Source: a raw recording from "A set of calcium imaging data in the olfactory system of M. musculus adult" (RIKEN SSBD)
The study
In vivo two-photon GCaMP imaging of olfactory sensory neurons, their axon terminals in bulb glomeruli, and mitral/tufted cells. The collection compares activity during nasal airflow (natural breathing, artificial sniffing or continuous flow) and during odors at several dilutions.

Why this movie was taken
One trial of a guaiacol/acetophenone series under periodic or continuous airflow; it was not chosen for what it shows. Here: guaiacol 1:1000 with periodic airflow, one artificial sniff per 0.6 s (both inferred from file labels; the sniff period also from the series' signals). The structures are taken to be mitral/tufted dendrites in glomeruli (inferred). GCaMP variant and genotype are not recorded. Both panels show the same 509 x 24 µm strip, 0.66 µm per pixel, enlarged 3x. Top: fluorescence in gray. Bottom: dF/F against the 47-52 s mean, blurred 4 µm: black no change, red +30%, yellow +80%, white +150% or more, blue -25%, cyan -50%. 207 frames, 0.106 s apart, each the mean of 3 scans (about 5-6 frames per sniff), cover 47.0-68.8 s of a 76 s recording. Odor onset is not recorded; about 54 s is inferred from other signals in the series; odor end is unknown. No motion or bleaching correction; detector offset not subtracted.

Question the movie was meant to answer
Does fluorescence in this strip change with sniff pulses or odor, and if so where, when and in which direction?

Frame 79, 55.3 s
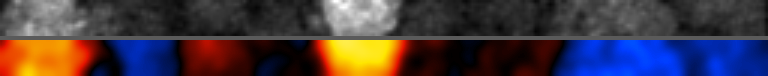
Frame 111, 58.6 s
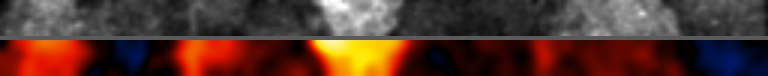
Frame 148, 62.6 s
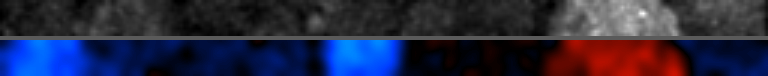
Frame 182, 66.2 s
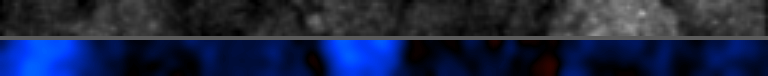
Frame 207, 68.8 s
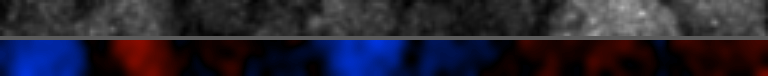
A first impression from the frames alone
Odor moves one glomerulus to a later sniff phase, while another suppressed domain keeps its timing. Measured in the notes: the brightest glomerulus is within about 0.05 s of the opposite end under airflow, 0.20-0.27 s behind it in nine odor sniffs, and back in step afterwards. The 45-µm domain is pressed down without a shift. Inference: lateral inhibition or altered sensory input may delay one glomerulus and only scale another, so an unexcited glomerulus could carry odor information in its timing. Loss of an early component, leaving a late one, could mimic a true delay.

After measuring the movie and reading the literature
Odor delays one glomerulus's sniff rhythm, advances neighbours
During guaiacol, one glomerulus that the odor did not raise on average kept pulsing with each sniff at about half strength and roughly 0.09 s late in 8 of 9 odor sniffs, while odor-excited glomeruli and a dimmed one between them pulsed about 0.06 s early.

What cannot be tested comes first: no movie here images sensory input or silences interneurons, so the cause is open. Everything below concerns one strip and one delayed glomerulus.

Under periodic airflow most glomeruli in this strip pulse once per 0.6 s sniff. The first reader reported that guaiacol moves the brightest glomerulus to a later phase and leaves a suppressed neighbour on time. The first half holds; the second does not.

The bright glomerulus was later than all 12 pre-odor sniffs in 8 of 9 odor sniffs in this trial, and in 8 of 9 in the second guaiacol trial; the first odor sniff was slightly early in both. The mean delay was 0.094 and 0.092 s, with recovery afterwards. Acetophenone, which excites this glomerulus, made it earlier in 9 of 9 sniffs in each of two trials.

Three corrections matter. The reader's lag uses the opposite-end tuft as clock, and that tuft itself advances by 0.066 s. The 45-µm neighbour advances in 9 of 9 sniffs in both guaiacol trials, even in its darkest core. The bright glomerulus is not lowered on average; its modulation halves. The far-right domain is dimmed with no mean shift, but single sniffs scatter from -0.18 to +0.05 s, so a domain that is only scaled is not established.

The processing is unlikely to be the cause. Simulated three-scan averaging without a true shift never gave more than 0.033 s. Gamma, drift and focus checks agree. There is no sniff trace: sniff periods of 0.597-0.600 s give delays of 0.11-0.07 s, while the 0.155 s split from the neighbour does not depend on the period. Stray light from earlier-peaking glomeruli would advance, not delay, it; a little bleed does exist beside excited domains.

The cause is inferred. The airflow rhythm minus a fraction of an excited glomerulus predicts the other trial well (R2 0.78, 0.76), as expected if inhibition removes the early part. But a plain copy delayed by 0.095 s predicts slightly better (0.83, 0.81), and the largest excited glomerulus is a poor subtractor (0.33, 0.50). Changed sensory input is nearly as likely; odor inhibition of sensory neurons is in print. One experiment found inhibition from other glomeruli without a phase shift.

The source is probably Iwata and colleagues 2017, whose title, seen only in reference lists, names phase coding of odor identity; it was not available. The nearest paper opened reports odor-evoked advance in mitral cells. What may be left as new is one glomerulus without a mean change that shifts later to guaiacol. This is a clear, repeatable case of a known kind.

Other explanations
1. Altered sensory-neuron input (about 35%): receptor-level inhibition of airflow-driven firing, or weak late activation. For: this glomerulus responds strongly to acetophenone (mean 1.57-1.68); OSN inhibition/antagonism is reported (PMC7335155); a plain delay fits best. Against: nothing here images OSN input, so it is open.
2. Early (tufted) and late (mitral) cells in one glomerulus, the early ones suppressed (about 12%). Uniform phase neither shows nor excludes it.
3. Stray light (<5%). Excited domains peak EARLIER (0.42-0.49 s), so bleed would advance, not delay. Most of x425-505 keeps its own phase; x405 and x525 do take the excited phase in movie 23, so a little bleed exists beside excited glomeruli. Subtracting x410-530 leaves 0.084-0.088 s.
4. Clock drift (<5% for the relative effect): domains shift in opposite directions at once. Absolute sizes do depend on the assumed period. All three main domains drift later by 0.03-0.08 s across the odor sniffs, which clock drift or adaptation could give.
5. Sampling, averaging, display, focus (<3%): see tried_and_rejected.
6. For the neighbour's advance: bleed from excited flanks may contribute (its odor waveform is 95% explained by the x190-240 trace alone), but the advance is uniform to its core.

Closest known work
Nearest opened: PMC7378796: putative mitral cells advance with excitatory odors (268.6 to 206.7 ms), putative tufted cells do not. Same: phase moves with odor. Differs: single cells and excitatory advance; in the passages read, no glomerular delay without mean rise.
Nearest by title, not opened (no PMC copy found): Iwata 2017, probably the source, with odor phase shifts as its thesis.
PMC5179112 (passages read): optical inhibition via other glomeruli cut M/T firing WITHOUT a phase shift (centroid 0.114 vs 0.108 rad); their model gives phase shifts mainly through intraglomerular inhibition. Speaks against a simple interglomerular delay.
PMC6597857 (passages read): artificial inhalation, two-photon; M/T onsets later and more diverse than OSNs, inhalation-linked suppression present. This shift is not in the passages read.
PMC8578712 (passages read): suppressed M/T glomeruli; suppression largely not presynaptic inhibition of OSNs.
PMC7335155 (passages read): OSN inhibition/antagonism, basis of rival 1.
PMC10957668 (opened, no match).
Left as new, at most: one glomerulus with unchanged mean that shifts later to one odor and earlier to another.

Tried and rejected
Sampling and averaging: 1000 simulated traces with 3-scan averaging, random start phase, modulation cut to 0.45 and no true shift gave -0.0002 ± 0.0099 s, largest 0.033 s, against 0.09 s seen. Display gamma: delay 0.091-0.095 s under three exponents. Saturation 0.003% in the bright glomerulus. Lateral drift: none in this movie; at most 1 px in three acetophenone movies. Focus: fine texture of the bright glomerulus correlates 0.95 and 0.94 between pre and odor (0.99, 0.98 between pre halves), contrast steady, no vertical shift; some fall in correlation remains, so a small axial movement is not excluded. Scaling without shift fails. Excerpt: only 47.0-68.8 s of 76 s is shown, with 9 odor sniffs; it cannot make opposite shifts but limits recovery. Strip blur could mix neighbours at borders only. Not decided: shifted copy or early part removed. Side result, not pursued: after acetophenone the bright glomerulus pulses about 0.28 s from its pre-odor phase in 2 of 2 periodic trials, so its airflow phase is not fixed.

